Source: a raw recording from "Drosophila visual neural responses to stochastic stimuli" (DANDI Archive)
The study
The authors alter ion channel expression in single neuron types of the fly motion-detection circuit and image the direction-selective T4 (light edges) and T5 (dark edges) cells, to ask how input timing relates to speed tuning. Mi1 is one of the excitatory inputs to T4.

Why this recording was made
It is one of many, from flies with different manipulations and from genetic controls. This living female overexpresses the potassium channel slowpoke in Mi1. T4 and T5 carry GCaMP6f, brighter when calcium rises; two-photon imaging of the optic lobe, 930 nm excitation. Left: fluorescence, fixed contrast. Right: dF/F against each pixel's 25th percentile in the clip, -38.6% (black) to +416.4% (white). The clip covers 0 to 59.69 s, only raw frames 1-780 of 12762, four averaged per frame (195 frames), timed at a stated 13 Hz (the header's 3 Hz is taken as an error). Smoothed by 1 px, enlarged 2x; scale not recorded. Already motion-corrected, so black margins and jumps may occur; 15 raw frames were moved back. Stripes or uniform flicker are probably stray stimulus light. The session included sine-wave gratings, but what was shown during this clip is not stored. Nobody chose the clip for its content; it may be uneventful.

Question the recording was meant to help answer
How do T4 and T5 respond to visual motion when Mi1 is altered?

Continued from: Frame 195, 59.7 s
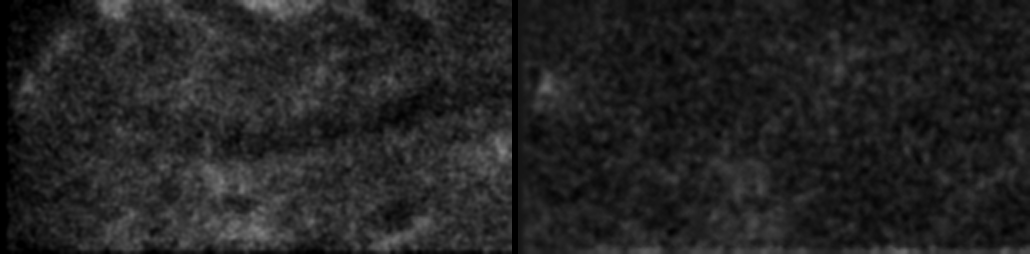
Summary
T4 and T5 detect moving light and dark edges, respectively. Other work shows that their direction selectivity comes from differently timed dendritic inputs, including Mi1 onto T4, and that their axons map visual space onto lobula plate layers with different preferred directions (PMC5582866). Here GCaMP6f reports a mostly resting population with brief calcium events. After a small local response at 6.5 s and a burst at several sites at 9.8-10.8 s, four waves sweep along the main band, each group clearing as the next is recruited. The first two (11.4-14.5 and 23.4-26.2 s) run from the rounded end to the open end, deep in the band; the last two (32.6-35.4 and 44.9-47.4 s) run the opposite way, along the strip's border. Weaker activity across the strip accompanies them. Stationary local responses follow at 16-18.5, 27-28, 37.8-41 and 49-51 s. The 10 s pattern returns, weaker, at 58-59.4 s, and the population is nearly at rest by 59.7 s. A Mi1-driver control and two other Mi1-slowpoke flies show the first and third sweeps within about 1 s of the same recording times, and two of these three clearly show all four. Edges in a programmed stimulus are therefore the best explanation. Focus changes remain a partial influence.

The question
This movie answers it only in part. In a fly with extra slowpoke in Mi1, the T4/T5 population still produces strong, transient, spatially ordered responses (12.9, 24.3, 33.8, 46.5 s), with rest between them (32.3 s), and opposite sweeps use different depths, as direction-selective layers would. A control fly shows the same arrangement, so neither the sweeps nor the layering are a consequence of slowpoke. The movie cannot show altered speed tuning, because stimulus speeds, directions and edge polarities are not stored, one control fly is too few for comparing response sizes, and T4 and T5 share one indicator. Strong responses do not prove that T4 is intact, since T5 could supply them, and quiet periods do not show suppression by slowpoke.

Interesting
1. Sweeps in opposite directions occupy adjacent depths of the main band, separated by nearly half its thickness, and each depth is reused when its direction recurs. These are probably two neighbouring lobula plate layers with opposite preferences (1 and 2, or 3 and 4). I am confident of the segregation, which the control fly and, at least for the first and third sweeps, two other slowpoke flies share, and unsure which layers they are. Test: align with the stimulus log and map directional tuning pixel by pixel.

2. The second sweep in each direction is weaker than the first (about 0.6 to 0.7 of its strength), in the control too, and different local sites respond afterwards: a mid-band branched group after the first of each pair, a site near the open end after the second. The two may be edges of opposite polarity, favouring T4 and T5 differently, or repeats with adaptation. Low to moderate confidence. Test: known light and dark edges, with T4- or T5-specific indicators, compared between slowpoke and control flies; a selective change in the light-edge sweep would implicate Mi1.

3. Neurites across the strip respond to both sweep directions, weakly, at positions shifted toward the open end whichever way the wave runs (12.3-13.8 and 34.8-35.1 s). Columns probably cross the strip obliquely, with little delay. They might be dendrites, where all four subtypes share one layer (PMC7240302), rather than axon terminals. Low confidence. Test: volumetric imaging with a structural marker to identify the neuropil.

